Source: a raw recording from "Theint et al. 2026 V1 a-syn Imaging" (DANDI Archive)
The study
Thy1-jRGECO1a mice were injected in primary visual cortex (V1) with either alpha-synuclein pre-formed fibrils, which seed aggregates like those of Lewy body dementias, or a control solution. They were imaged awake through a cranial window over the following months, to ask how cortical alpha-synuclein pathology affects spontaneous and visually evoked neuronal activity.

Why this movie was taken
It is one of many recordings in the collection, not chosen for what it shows, and may be uneventful. The awake, head-fixed mouse faces a black screen, 4 months after injection; which injection it received is not stated. Plane in upper-layer V1, 87 µm deep. Left: fluorescence of the red calcium indicator jRGECO1a, which brightens in neurons and their processes when they fire; it does not report aggregates. Right: same field, rise above each pixel's 30th percentile in this clip, 0% (black) to +124% (white), smoothed; faint flickering grain is photon noise. Pixels 1.1 µm. Excerpt of 600 of 3000 raw frames (10 per s), 4 averaged per frame: 150 frames, 0.4 s apart, 0 to 59.6 s. Rigidly aligned; motion in depth remains; bleaching uncorrected. Brief events are blurred by averaging. No stimulus times.

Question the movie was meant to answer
Which neurons or processes in this field become active without patterned visual stimulation, when, how often, and alone or together?

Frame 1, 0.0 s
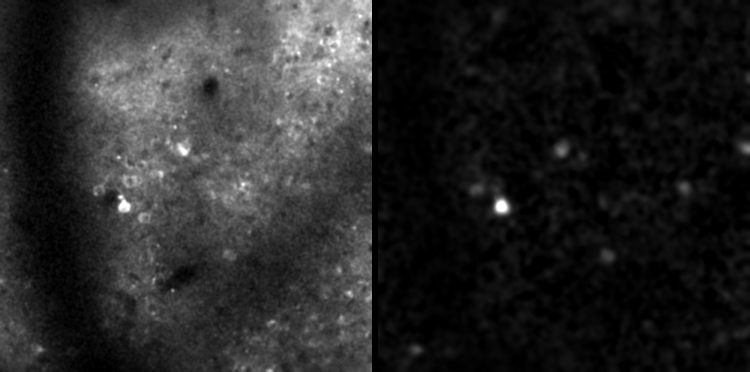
This is upper-layer mouse V1, where mostly excitatory neurons (the usual Thy1 population) sit in a felt of dendrites and axons. At 87 µm, near the layer 1/2 border, much of that diffuse neuropil probably includes apical tufts of deeper pyramidal cells. Several somata appear as rings because jRGECO1a is largely kept out of the nucleus; the broad dark bands are probably shadows of overlying surface vessels, and the compact dark spots vessels within the tissue.

When a neuron spikes, calcium enters through voltage-gated channels, binds the indicator and brightens it, then is pumped out over roughly a second, so bursts show better than single spikes. Even with a black screen, recurrent, thalamic and arousal-related inputs keep awake V1 active. The clip asks which cells fire, and whether together; it cannot show aggregates or reveal which injection was given.

Activity is sparse now. One soma in the small cluster beside a dark, vessel-like gap is at the top of the rise scale, so it has probably just fired a burst. A few scattered somata or processes are weakly raised, while most of the neuropil stays near baseline, arguing against a field-wide event. One frame cannot tell whether these signals are rising or decaying.

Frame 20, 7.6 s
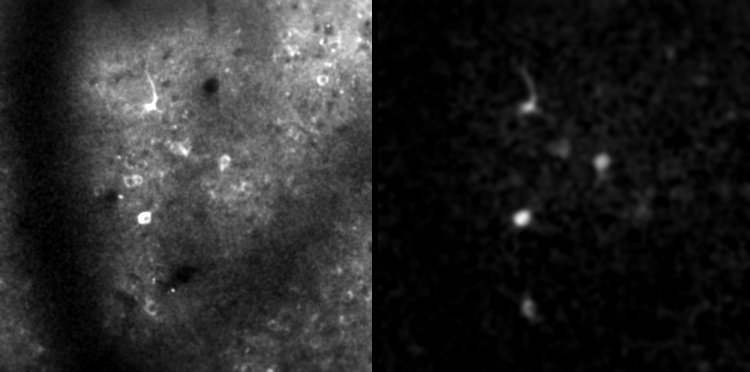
V1 is firing in sparse, shifting bursts. The soma that was at the top of the scale falls to about a fifth of its signal within 0.8 s, so its burst was already ending, and a cell at the field edge peaks at 1.2 s. At 2.8 s a soma between the cluster and the compact vessel above fires strongly. By 3.2 s another cell lights along one long thin process, probably a dendrite, with spikes spreading back from the soma and opening calcium channels along it, though a local dendritic spike is possible.

The field is almost silent at 5 s and again at 6 s, broken by a brief second rise of the soma between cluster and vessel at 5.6 s.

The soma just below the cluster then jumps to the top of the scale at 6.8 s and is still high at 7.6 s, so it probably kept firing. The cell with the long process lights again over the same second, a dimmer body below is fading, and a neuron farther into the tissue joins at 7.6 s. The tissue between them stays mostly quiet, so this is a small co-active set. Shared cortical or arousal input could explain it, but so could chance.

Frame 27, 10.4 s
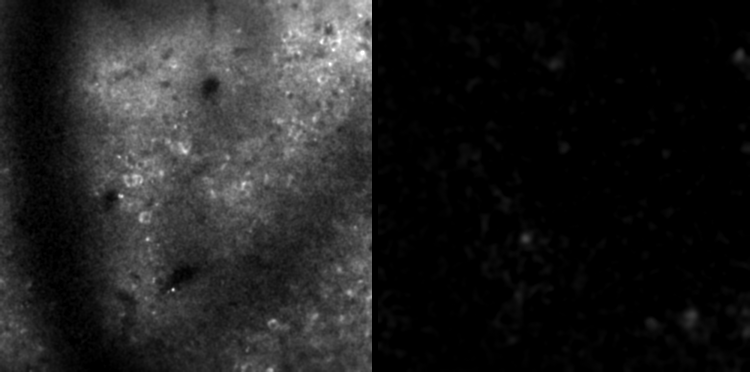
The network fires in two brief co-active episodes about two seconds apart, with mostly different neurons in each. The first dissolves unevenly: the soma just below the cluster and the cell with the lit process dim by 8.0 s, while the soma between the cluster and the compact vessel brightens beside a neighbour still high. All four are well down by 8.4 s, as a soma in the denser region rises modestly.

The soma between cluster and vessel rises again by 8.8 s and peaks in the second episode at 9.6 s. It was also active at 2.8 and 5.6 s, so it is firing repeated bursts. It is joined by a ring-shaped soma near the lower edge, some cells at the field edge and a new compact body with two thin processes, probably dendrites meeting a soma or branch point. The lower-edge soma halves within 0.4 s, and all are weak or dark by 10.4 s.

The resting rings by the vessel stay visible, so movement in depth alone is an unlikely cause. Repeated grouping followed by quiet modestly favours shared input, but chance remains possible.

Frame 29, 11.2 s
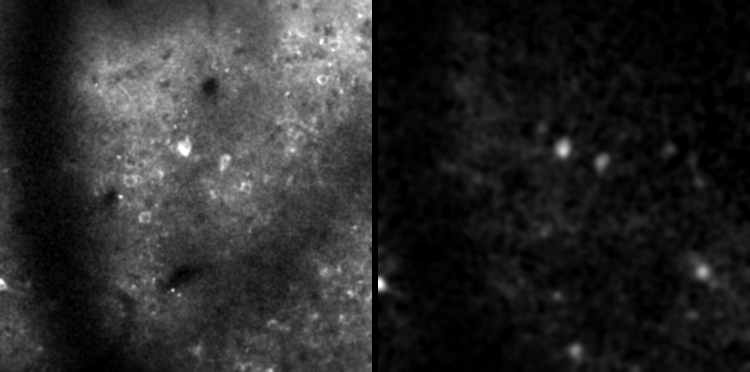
A third group of neurons becomes active, about 1.5 s after the last episode, with a staggered start. At 10.8 s a weakly raised cell beyond the diagonal vessel shadow brightens slightly while a nearby neuron begins to rise; by 11.2 s the first has faded and the second is strong. It is joined abruptly by the soma between the cluster and the compact vessel and its neighbour farther into the tissue, by a cell at the field edge across the broad shadow, and by a weaker soma near the lower edge.

The soma between cluster and vessel goes from near baseline at 10.8 s to almost +90% in a single step, so it probably fired a burst within the last few hundred milliseconds. This is its third episode in under four seconds.

The neuropil between the active cells is slightly raised too, which could reflect shared input, perhaps with arousal, although light spreading from active cells would add to it. The vessels, the dark nuclei and the resting rings of the vessel-side cluster keep their contrast, so the near-doubling in the brightest cells looks like firing rather than tissue moving in depth.

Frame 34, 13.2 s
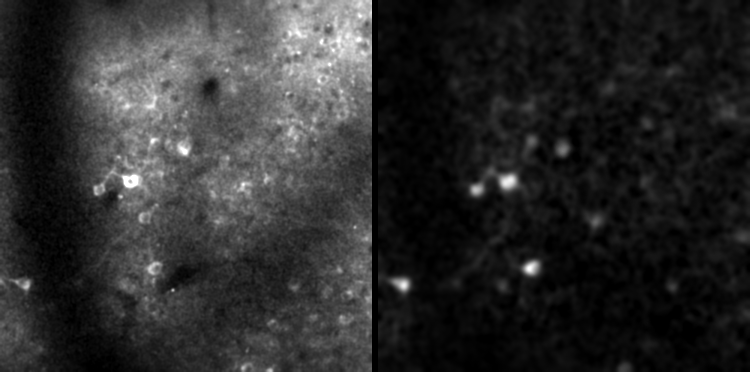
The third group outlasts the earlier ones, then gives way to different neurons. The soma between the cluster and the compact vessel peaks at 11.6 s and stays near or above +100% until 12.8 s, longer than calcium from one brief burst should last, so it probably kept firing. A fine process pointing from it toward the cluster is lit at the peak, probably one of its dendrites. Its neighbour fades sooner. Others join only briefly: a soma beside the cluster is strong at 12.0 s and near baseline by 12.4 s, as thin processes nearer the broad vessel shadow, probably dendrites, light and fade over the same period.

By 12.8 s a soma beside the lower vessel and a cell with a thin process across the broad shadow are bright. At 13.2 s two vessel-side cluster somata rise sharply, a faint process beside them, as the first soma falls to half.

Other resting rings, the vessels and the dark nuclei keep their contrast through this handover, so it is mostly one set of neurons falling quiet as another fires, not the tissue changing depth.

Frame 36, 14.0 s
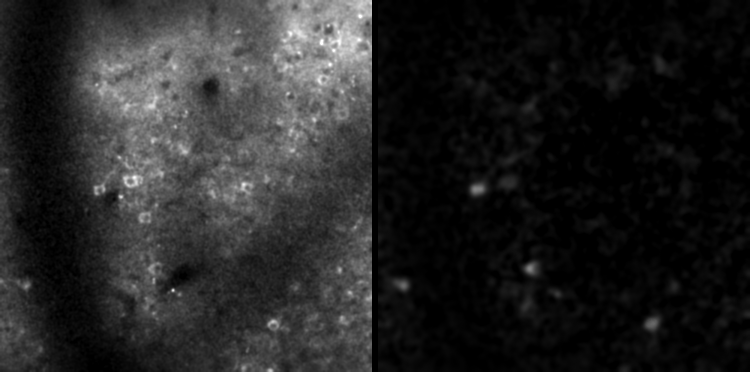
The group is shutting down, and its neurons peak one after another rather than all at once. In the vessel-side cluster the brighter soma has lost about two fifths of its signal by 13.6 s, just as its smaller neighbour reaches its peak, so the two probably fired their main bursts a few hundred milliseconds apart. The faint process seen earlier now lights as a curved line running into the smaller soma, so it is probably that cell's dendrite, filled with calcium by spikes spreading back from the soma. By 14.0 s both somata have dropped and the dendrite has lost about two thirds of its signal, much the same fraction as its soma.

The cluster's rings stay sharp throughout, so this decline mostly reflects calcium being cleared after firing stops. The soma beside the lower vessel and the cell across the broad shadow also fall, to half or less of their peaks.

Beyond the diagonal shadow, one soma brightens briefly at 13.6 s and the lower-edge soma begins to rise at 14.0 s, its ring brightening in place, so activity is already moving elsewhere.

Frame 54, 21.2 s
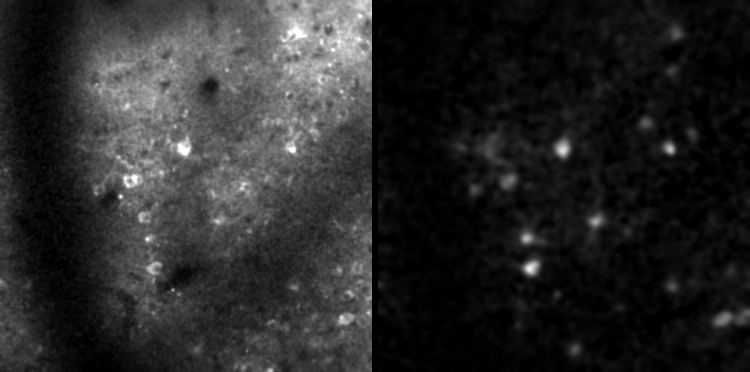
V1 passes through several seconds in which single neurons fire in turn, then recruits a scattered group within about a second. The lower-edge soma peaks at 14.4 s, the soma just below the cluster at 15.2 s, and the soma between the cluster and the compact vessel fires a strong burst at 16.8 to 17.2 s, above +100%. The lower-edge soma fires again at 18.0 s, and the field is nearly silent at 20.0 s.

At 20.4 s several bodies begin to rise together. A small body below the cluster with a side process, probably a dendrite, peaks at 20.8 s beside a soma bordering the denser region. By 21.2 s at least eight cells or processes are up, led by the soma beside the lower vessel and the soma between cluster and compact vessel.

The neuropil between them is about 5% up, against 1% at 20.0 s. Vessels, dark nuclei and quiet rings are unchanged while only scattered bodies brighten, so firing explains the group better than movement in depth. Near-simultaneous onsets strengthen the case for shared input, perhaps arousal, though no behaviour is shown.

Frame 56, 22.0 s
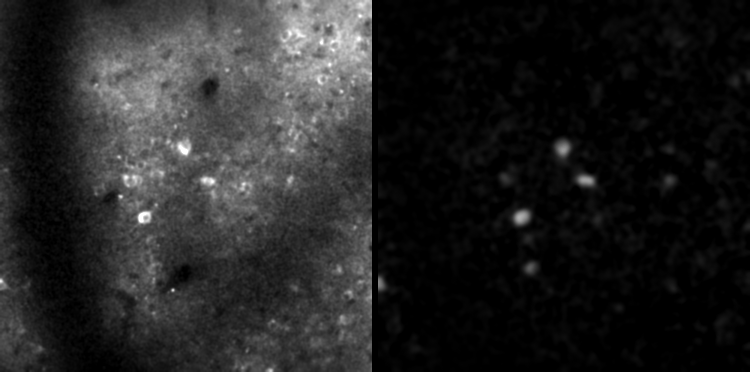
The scattered group is already breaking up, and two neurons carry most of the activity before a third joins. By 21.6 s most of the cells raised at 21.2 s have dimmed sharply. The soma between the cluster and the compact vessel climbs to its peak instead, so it probably kept firing. The soma just below the cluster, a resting ring at 21.2 s, jumps to the top of the scale within 0.4 s, with faint processes on either side, probably dendrites reached by its spikes.

By 22.0 s both have fallen by roughly two fifths, as calcium is cleared, while an elongated soma in the central tissue rises abruptly. The soma beside the lower vessel declines steadily, to about a third of its peak in 0.8 s, which is the pace expected when firing stops and calcium is pumped out.

The leaders reach their peaks 0.4 s or more apart, so whatever recruited the group did not drive one synchronous volley; shared excitability, with each cell firing at its own moment, fits better.

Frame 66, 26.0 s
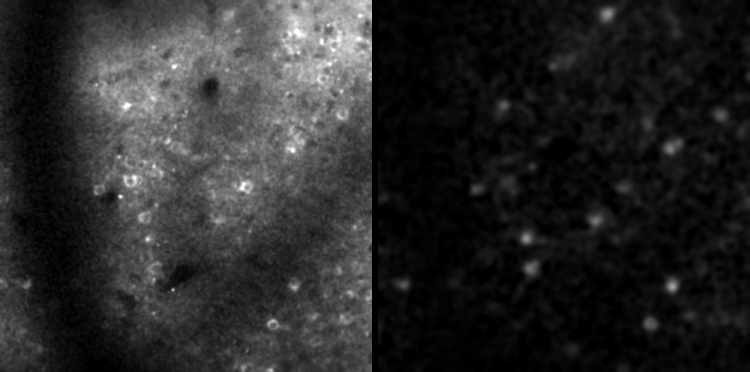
V1 finishes one burst of activity, falls almost silent, then recruits a scattered group again. At 22.4 s the soma just below the cluster rebounds to about +100%, a second burst within a second, while the elongated central soma peaks and a cell at the field edge across the broad shadow tops the scale. By 22.8 s these are fading as others take over: a soma with a short process beside the cluster, probably its dendrite, one at the edge of the diagonal vessel shadow, and a pair toward the denser region. Nearly all drop together by 23.2 s, and at 24.0 s only the lower-edge soma is raised.

A cluster soma then climbs from 24.8 to 25.2 s while its neighbours' rings hold steady, so this is probably repeated spiking; a central body joins it.

By 26.0 s that soma has faded and about nine others are moderately raised, with neuropil up about 6%. The soma beside the lower vessel leads at 25.6 s and others follow 0.4 s later. Vessels and dark nuclei are unchanged, so this fits another shared, loosely timed increase in excitability.

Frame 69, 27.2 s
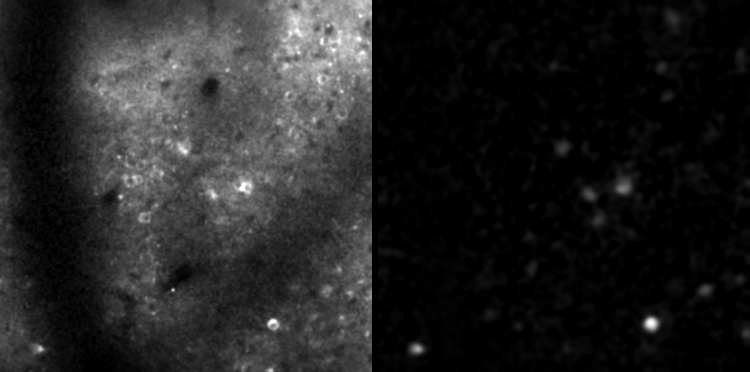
V1 trades a broad, weak group for a few strongly firing neurons. Most cells raised at 26.0 s dim sharply by 26.4 s, including the cluster's outlying soma and the soma beside the lower vessel. The neuropil falls back too, so the broad activation lasted only about a second.

The lower-edge soma does the opposite, climbing steadily from a modest rise at 26.0 s to the top of the scale at 26.8 s and barely dimming by 27.2 s. Its ring stays in view, so repeated spiking is probably adding calcium faster than the cell can clear it.

Others join by 26.8 s: a ring-shaped central soma, a cell across the broad shadow and nearer the lower edge than the one active at 13.2 s, and the soma between the cluster and the compact vessel, which rises only moderately. The last two are already fading at 27.2 s as a neighbour of the central soma appears. Those staggered starts suggest loosely overlapping bursts rather than one shared volley.

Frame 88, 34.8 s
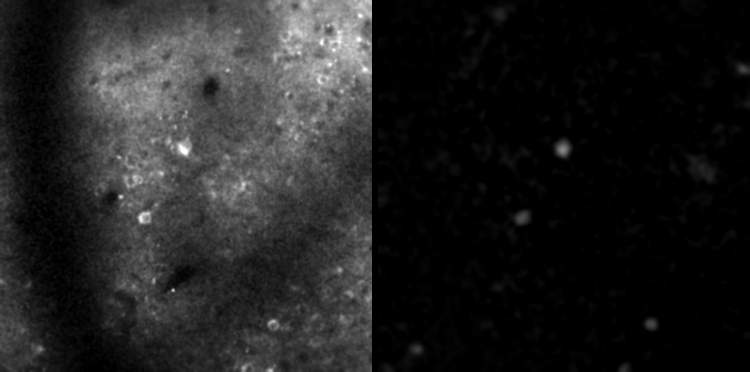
V1 keeps a few neurons active in turn while one fires for a long stretch. The soma between the cluster and the compact vessel flickers weakly around 28 s, climbs to a moderate level near 31 s, tops the scale at 33.6 s and falls by roughly half by 34.8 s. Calcium from a single burst should clear within about a second, so this cell probably spiked repeatedly for about four seconds, hardest near 33.6 s.

The soma just below the cluster fires at 28.0 s with a smaller burst at 28.8 s, and again weakly at 34.0 s. A wedge-shaped soma farther into the tissue rises at 28.4 s, then leads at 32.8 s, about a second before the other two. It is a different cell from the elongated soma active around 22 s, so there is no fixed pairing here that would point to a common input.

The lower-edge soma decays to its resting ring by 28.4 s, as expected once firing eases, and returns with a modest burst at 34.0 s that is already fading at 34.8 s.

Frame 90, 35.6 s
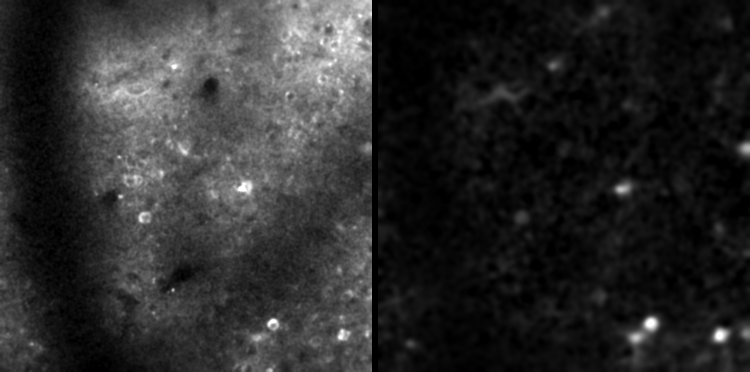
V1 hands activity to a new scattered group as the cells that had been leading go quiet. The long-firing soma between the cluster and the compact vessel drops almost to baseline by 35.2 s. The soma just below the cluster peaks then and has lost two thirds of its signal 0.4 s later, so it probably fired one short burst.

The lower-edge soma jumps from about +30% at 34.8 s to +100% at 35.2 s and the top of the scale at 35.6 s, its ring brightening in place, so it is firing again and harder than at 34.0 s. By 35.6 s a neighbour, another strong soma farther along the lower edge and a cell at the field edge join it. The ring-shaped central soma seen at 26.8 s also rises.

A wavy process lights in the upper neuropil, with no clear soma attached. It is probably a dendrite of a cell outside this plane. The surrounding neuropil is about 7% up, against near baseline a second earlier, which hints at broader input to dendrites here, although light spreading from active cells could add to it.

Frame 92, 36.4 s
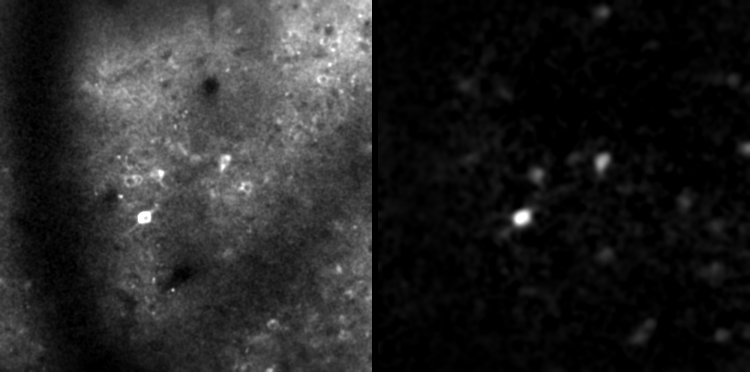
V1 lets the lower-edge group decay as the soma just below the cluster fires again. By 36.0 s the lower-edge somata have lost between a third and a half of their signal, and by 36.4 s they are near baseline. The lower-edge soma keeps about 55% and then 15%, the steady pace of calcium being cleared once firing stops; its dim ring is still there at rest.

The soma below the cluster is near baseline at 36.0 s, then tops the scale 0.4 s later. Its ring was already visible and thin processes light on either side, probably dendrites reached by its spikes. This is a second burst, just over a second after the one at 35.2 s.

The ring-shaped central soma fades as the wedge-shaped soma nearby, the one that led at 32.8 s, rises with the burst. The two lie only a few cell widths apart but are separate cells, active at different moments. The wavy process, briefly showing a second branch, has gone dark, so its calcium signal lasted under a second.

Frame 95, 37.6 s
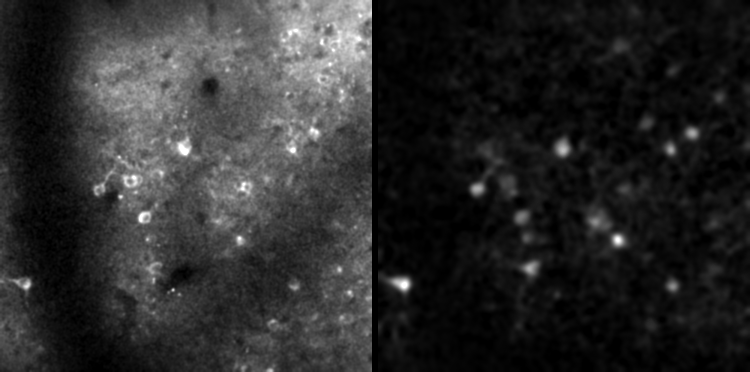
V1 passes from one strongly firing soma to the largest scattered group so far. The soma just below the cluster stays at the top of the scale through 36.8 s and is still bright at 37.2 s, so its second burst outlasted the one at 35.2 s. Its ring remains sharp as the signal halves at 37.6 s, consistent with calcium being cleared.

The soma between the cluster and the compact vessel climbs from faint at 36.8 s to its peak at 37.2 s, then dims by about a third.

By 37.6 s some ten bodies are clearly raised. A small central soma and the cell across the broad shadow are strong, the latter with its process lit. The cluster's outlying soma lights with its curved dendrite, alongside the soma beside the lower vessel; these two also rose together at 13.2 s. The neuropil is about 6% up, while vessels, dark nuclei and quiet rings are unchanged, so these are new bursts rather than cells carried into view. Seven bodies starting within 0.4 s is the clearest sign here of shared drive, even though the leaders peaked earlier.

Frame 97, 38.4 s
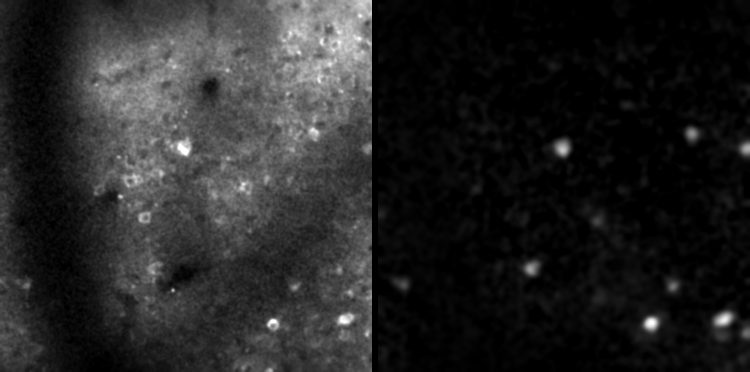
V1 hands activity from the scattered group to a few neurons near the lower edge, again with staggered peaks. An elongated soma there is a faint ring at 37.6 s, tops the scale by 38.0 s with a short process lit, probably a dendrite reached by its spikes, and is starting to fall at 38.4 s. That fits one strong burst. The ring-shaped lower-edge soma climbs through both steps, brightening in place, so it is probably still firing, while a soma above it peaks at 38.0 s and fades.

The soma between the cluster and the compact vessel rebounds to the top of the scale at 38.0 s, so its burst was not over at 37.6 s. A soma at the edge of the denser region and the soma beside the lower vessel peak with it.

The small central soma, the cell across the broad shadow and the cluster's outlying soma with its process decline meanwhile. Over about a second the group has therefore passed through early and late members, which looks more like a brief rise in excitability across the field than a single volley.

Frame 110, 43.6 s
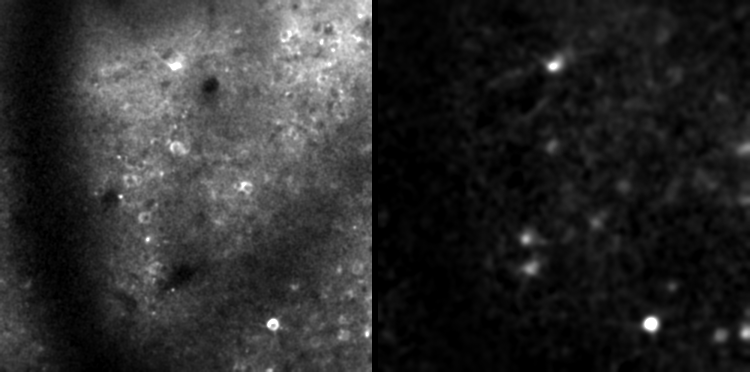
V1 goes almost silent, then restarts with different neurons taking turns. Nearly all the earlier activity has faded by 39.2 s, when the lower-edge soma fires once more, and that cell is near baseline by 40.0 s. At 40.4 s several scattered bodies rise at once, among them a soma bordering the denser region, the small body below the cluster and the soma above the lower-edge one. The last continues at 40.8 s beside two small bodies at the edge of the diagonal vessel shadow.

The lower-edge soma, a faint resting ring at 40.8 s, is at the top of the scale by 42.0 s and stays near it to 43.6 s. Other cells here lose nearly half their signal in 0.4 s once they stop, so repeated spiking is probably replacing calcium as fast as it is cleared.

Near the compact vessel, another soma climbs from faint at 42.0 s to near the top of the scale at 43.6 s, when fine processes light around it, probably dendrites reached by its spikes. The soma beside the lower vessel and the body below the cluster rise with it, and the neuropil is about 8% up, which could be shared input.

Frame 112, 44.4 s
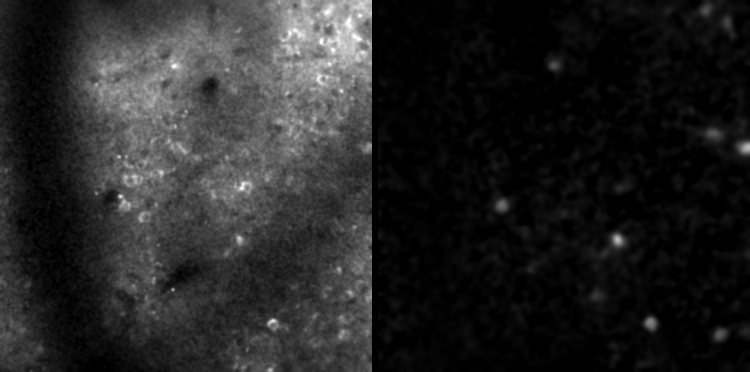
V1 winds this episode down, with only a few neurons joining as the leaders go quiet. The soma near the compact vessel is faint by 44.4 s, so it probably fired one short burst. Its lit processes lose about four fifths of their signal by 44.0 s, while the soma keeps most of its own. Thin dendrites may clear calcium faster because they have more membrane for their volume, but the soma's peak is near the display ceiling, so the difference is probably overstated. The lower-edge soma holds near the top of the scale at 44.0 s and loses half its signal by 44.4 s with its ring in view, so its long run of firing has ended.

A cell at the field edge near the diagonal shadow jumps to +111% at 44.0 s, a small soma in the central tissue climbs through both steps, and the soma beside the cluster's vessel-like gap, which was ending a burst at 0.0 s, begins to rise only at 44.4 s.

The neuropil and the soma beside the lower vessel sink back together, so the broad rise lasted about a second.

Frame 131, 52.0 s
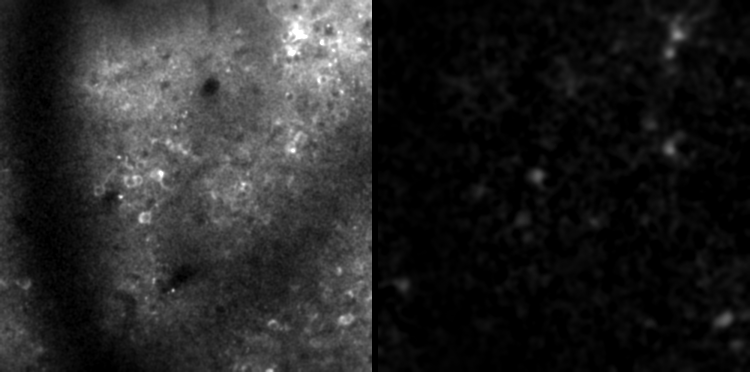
V1 keeps firing sparsely, with single neurons leading in turn until a small scattered group appears. The soma by the vessel-like gap is already at about +100% at 44.8 s, tops the scale at 45.6 s and is down by more than half at 46.8 s. A thin process running into it lights too, probably its dendrite. This is its first strong burst since the opening of the clip.

The soma between the cluster and the compact vessel, the earlier long-firing cell, is moderately raised around 46.4 s, near baseline at 48.0 and 49.6 s, and much higher at 50.4 s, so it fired two separate bursts. The soma above the lower-edge one peaks at 47.6 s, and the lower-edge soma is raised at 48.0 s and more strongly at 50.8 to 51.2 s.

Between those bursts, the small body below the cluster brightens by 49.6 s with its long side process, while the soma just above it stays quiet. It is therefore another cell, or another cell's dendritic branch point.

By 52.0 s a soma beside the cluster and bodies with processes in the denser region are up.

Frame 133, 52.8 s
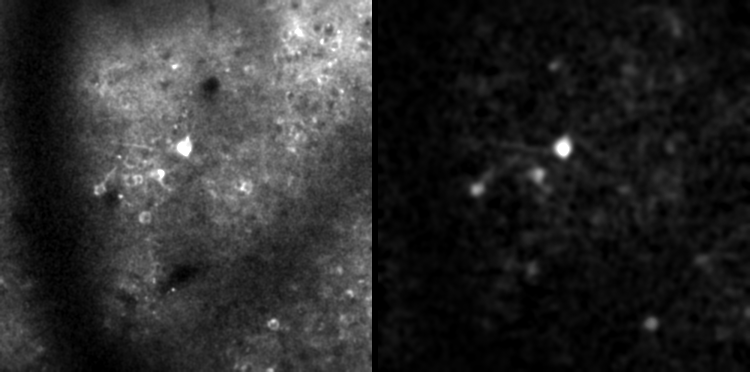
V1 shifts activity from cells in the denser region to neurons in and around the vessel-side cluster, led by one very strong burst. The soma between the cluster and the compact vessel, high at 46.4 and 50.4 s, climbs from baseline at 52.0 s to about +76% and then the top of the scale by 52.8 s. A thin process running from it toward the cluster lights too. The same line lit with this soma at 11.6 and 38.0 s, so it is probably one of its dendrites, reached by its spikes.

The soma beside the cluster is nearly at its plateau by 52.4 s and holds it, with a short process below. The cluster's outlying soma brightens more slowly, its curved dendrite joining by 52.8 s. Three neighbours thus rise within the same second but at different rates, which argues against one volley.

The denser-region bodies fade meanwhile. The neuropil is about 7% up, while vessels and dark nuclei keep their contrast, so the handover is a change in which neurons fire.

